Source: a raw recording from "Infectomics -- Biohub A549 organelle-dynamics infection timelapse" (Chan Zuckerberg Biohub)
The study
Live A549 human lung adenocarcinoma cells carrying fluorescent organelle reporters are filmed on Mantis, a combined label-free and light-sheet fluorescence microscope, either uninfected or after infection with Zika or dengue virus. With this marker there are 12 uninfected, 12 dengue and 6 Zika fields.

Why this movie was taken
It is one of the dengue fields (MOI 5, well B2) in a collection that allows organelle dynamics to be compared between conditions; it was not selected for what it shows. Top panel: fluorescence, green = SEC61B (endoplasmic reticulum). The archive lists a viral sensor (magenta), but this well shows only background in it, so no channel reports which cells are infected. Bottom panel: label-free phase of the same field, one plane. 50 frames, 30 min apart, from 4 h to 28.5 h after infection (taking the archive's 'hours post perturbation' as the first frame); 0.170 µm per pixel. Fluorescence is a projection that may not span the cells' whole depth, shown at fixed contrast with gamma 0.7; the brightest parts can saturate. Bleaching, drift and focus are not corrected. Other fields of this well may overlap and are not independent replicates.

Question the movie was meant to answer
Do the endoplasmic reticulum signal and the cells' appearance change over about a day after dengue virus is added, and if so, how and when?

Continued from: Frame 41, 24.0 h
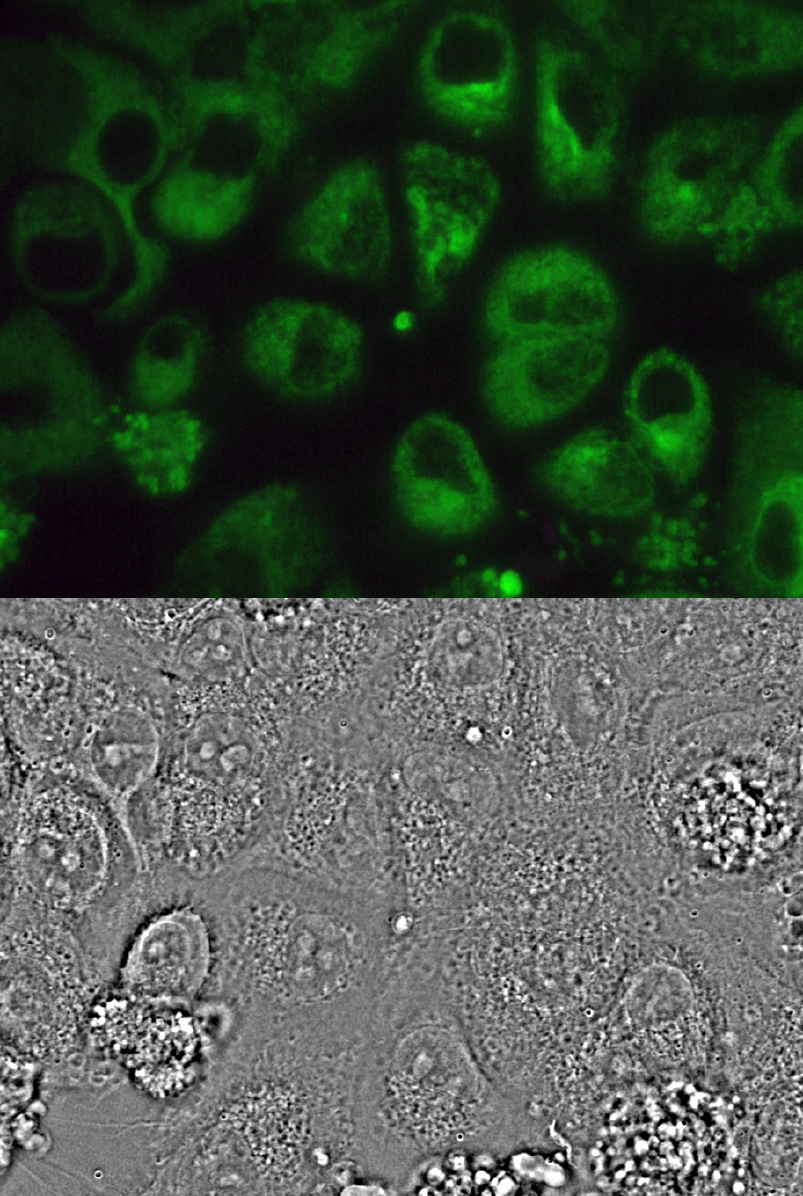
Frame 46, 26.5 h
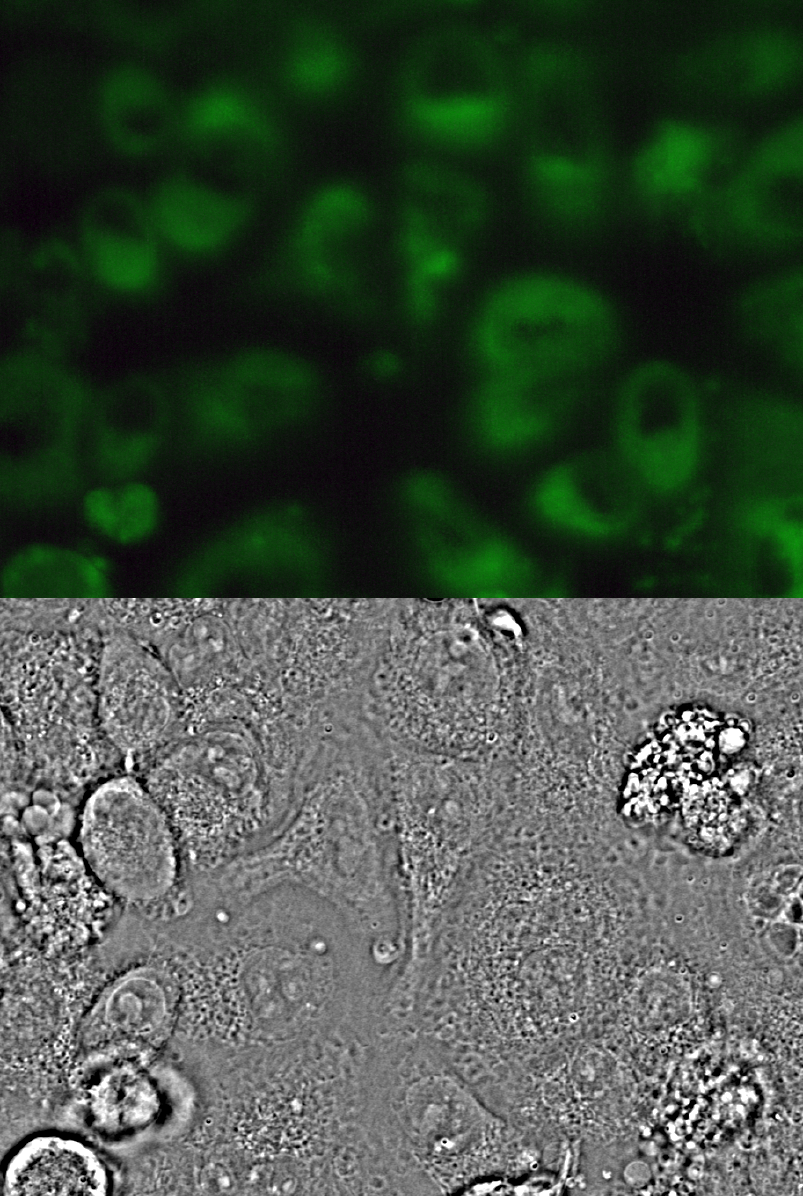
Death and division now proceed side by side. The keyhole-shaped cell at the upper left draws up into a thick, steep-edged body by 25.5 h and is two rounded, SEC61B-bearing daughters by 26 h. They then move apart, and a bright dot between them at 26.5 h is probably the midbody. Its left-hand neighbour still has nucleoli at 26 h but is a mass of blebs by 26.5 h, so collapse again takes under half an hour. At the upper right the dying cell's spread neighbour collapses by 24.5 h, leaving two adjoining blebbed corpses.

Older dying cells differ. The cell below the late-spreading daughter and another in the lower left corner become smoother, rounded bodies by 25.5–26 h, with SEC61B in a few lobes or an even disc. Active contraction has probably ended, perhaps with swelling toward secondary necrosis. At the right edge, another cell is packed with round vacuoles several micrometres wide, outlined by SEC61B; they may be dilated ER, or other vacuoles with ER squeezed between.

The round daughter flattens, so it survives. The patchy central cell's SEC61B gathers beside the nucleus by 25 h, so patchiness did not foretell death. Blur at 26.5 h is focus, not ER dispersal. Infection remains only one possible trigger.

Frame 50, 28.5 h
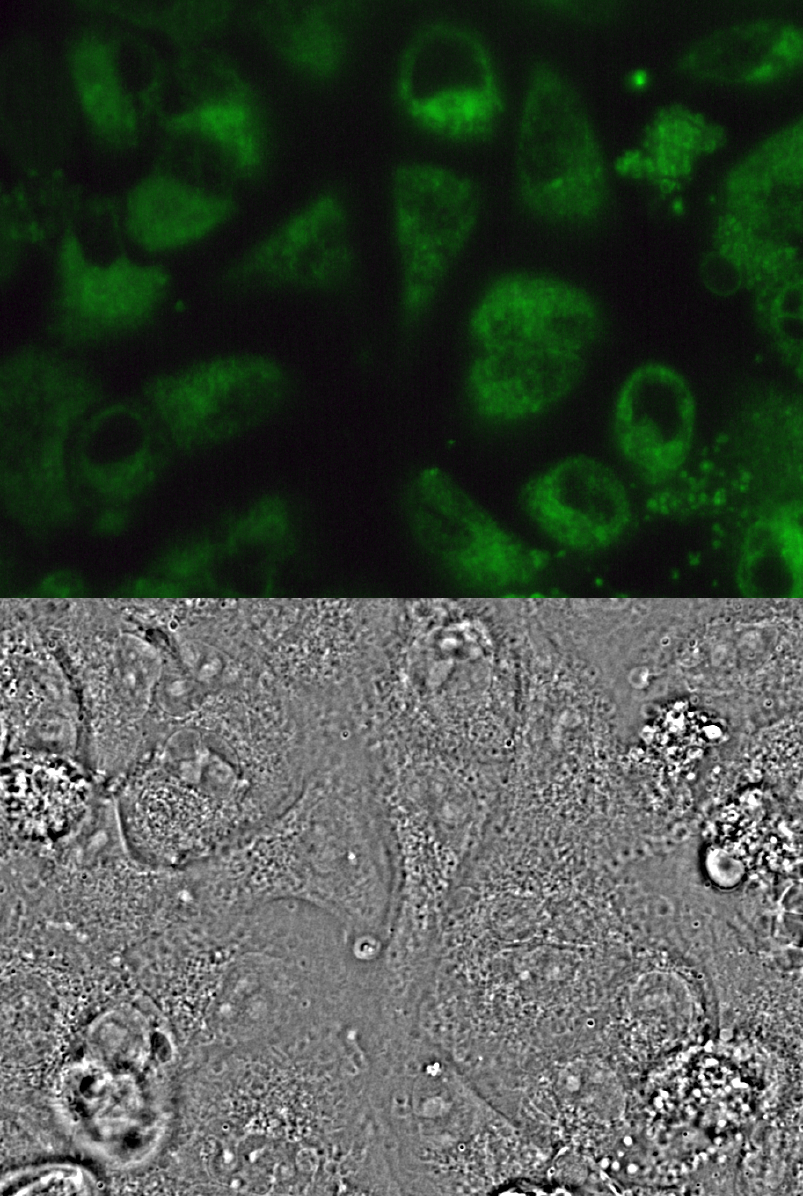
The surviving cells keep an ordered ER to the end, while the dying ones break up. The upper-left daughters re-spread: the lower loses its rounded shape by 27 h, and its SEC61B then lies mostly beyond the nucleus, away from its sister, as in earlier daughters. At 27 h lower sampling reveals lacy networks and sharp envelopes across the survivors, confirming that the 26.5 h blur was not ER dispersal; many nuclei veil again afterward.

The two upper-right corpses move apart; the later one to die stays rich in SEC61B and the earlier one is dimmer. Their left-hand counterpart condenses into a dense clump, probably completing apoptotic contraction. The corpse below the late-spreading daughter steadily loses SEC61B signal while its remains persist in phase, consistent with secondary necrosis, although height could contribute. At the right edge SEC61B still outlines a honeycomb of large vacuoles. Related Zika virus can produce ER-derived vacuoles (PMC6971992), but one cell cannot show that here.

Over the day, clustered deaths from 22.5 h are the main change, without a lasting sheet-wide ER rearrangement. Living areas dim, though: SEC61B falls to about half its 9.5–11.5 h level, against 80–90% in two uninfected fields. This makes bleaching alone an unlikely cause. Attributing either change to dengue requires an infection marker.

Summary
The ER is a continuous membrane system that wraps the nucleus, packs densely beside it and thins into a lacy network. SEC61B shows it following changes in cell shape. At 4 h the A549 cells form a spread, nearly continuous sheet. One spindle-shaped cell migrates in halting steps, clearest at 6–9 h, with ER reaching into its tail. From about 9.5 to 26 h, several cells retract, round and divide. SEC61B surrounds a cleared spindle region (15.5–16 h), then rings the daughters' nuclei as they re-spread. From 22.5 h, deaths accumulate: the spindle-shaped cell collapses into blebs within half an hour, at least three more cells follow by 24 h, and others at 24.5 and 26.5 h. SEC61B remains in many blebs, favouring apoptosis over immediate rupture. Later, some corpses become smoother and one loses signal, while a cell at the right edge fills with SEC61B-outlined vacuoles. Division continues nearby, with new daughters at 26 h. Surviving cells keep perinuclear ER to 28.5 h, but dimmer.

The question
Yes for appearance, partly for the ER. The sheet is intact at 4 h, divisions punctuate the middle of the movie (9.5–21 h), and blebbing deaths cluster from 22.5 h, with corpses plain at 28.5 h. Two other fields of this well and one of another dengue well also gain blebbing cells; two uninfected fields, from one well, show divisions but no comparable cluster. I see no lasting, sheet-wide ER rearrangement: compact juxtanuclear ER at 15.5 and 21 h was already present in some cells at 4 h. Brief dips in SEC61B, as at 7 and 22.5 h, occur in the uninfected fields too and reflect sampling. The late dimming is different. From about 21 h signal falls relative to the uninfected fields, to about 60–65% of its earlier ratio by 26–28.5 h, even when envelopes are sharp at 27 h. The other fields of this well fall similarly, the second dengue well less. Dengue is therefore a likely contributor to both changes, but few wells, focus differences and the lack of an infection marker prevent firm attribution.

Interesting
1. Deaths cluster from 22.5 h while neighbours divide. This could reflect uneven infection, bystander signalling or stress. I am confident of the timing in this field and of its absence from two uninfected ones, less so of the cause; another study of A549 cells at the same MOI reported little death at 28 h (PMC3966871). Test it with a caspase reporter, caspase inhibition and endpoint dengue NS3 or E staining, with more uninfected wells.

2. Living areas lose SEC61B signal late. Dengue and Zika viruses repress host translation (PMC5225315), which could starve the reporter; ER turnover, poorer cell health or sampling height could also contribute. I am moderately confident of the dimming and unsure of its cause. Test it with full-depth imaging, a second ER marker and a non-ER reporter, beside infection staining.

3. Bright SEC61B clumps appear as two cells round at 15.5–16 h and mostly fade in their daughters. Spheres at 9.5 and 13 h here and three clear uninfected ones lack clumps so bright. They could be mitotic ER gathering, reporter aggregation or viral membrane; confidence is low. Test it with correlative electron microscopy and dsRNA staining in infected and uninfected mitoses.

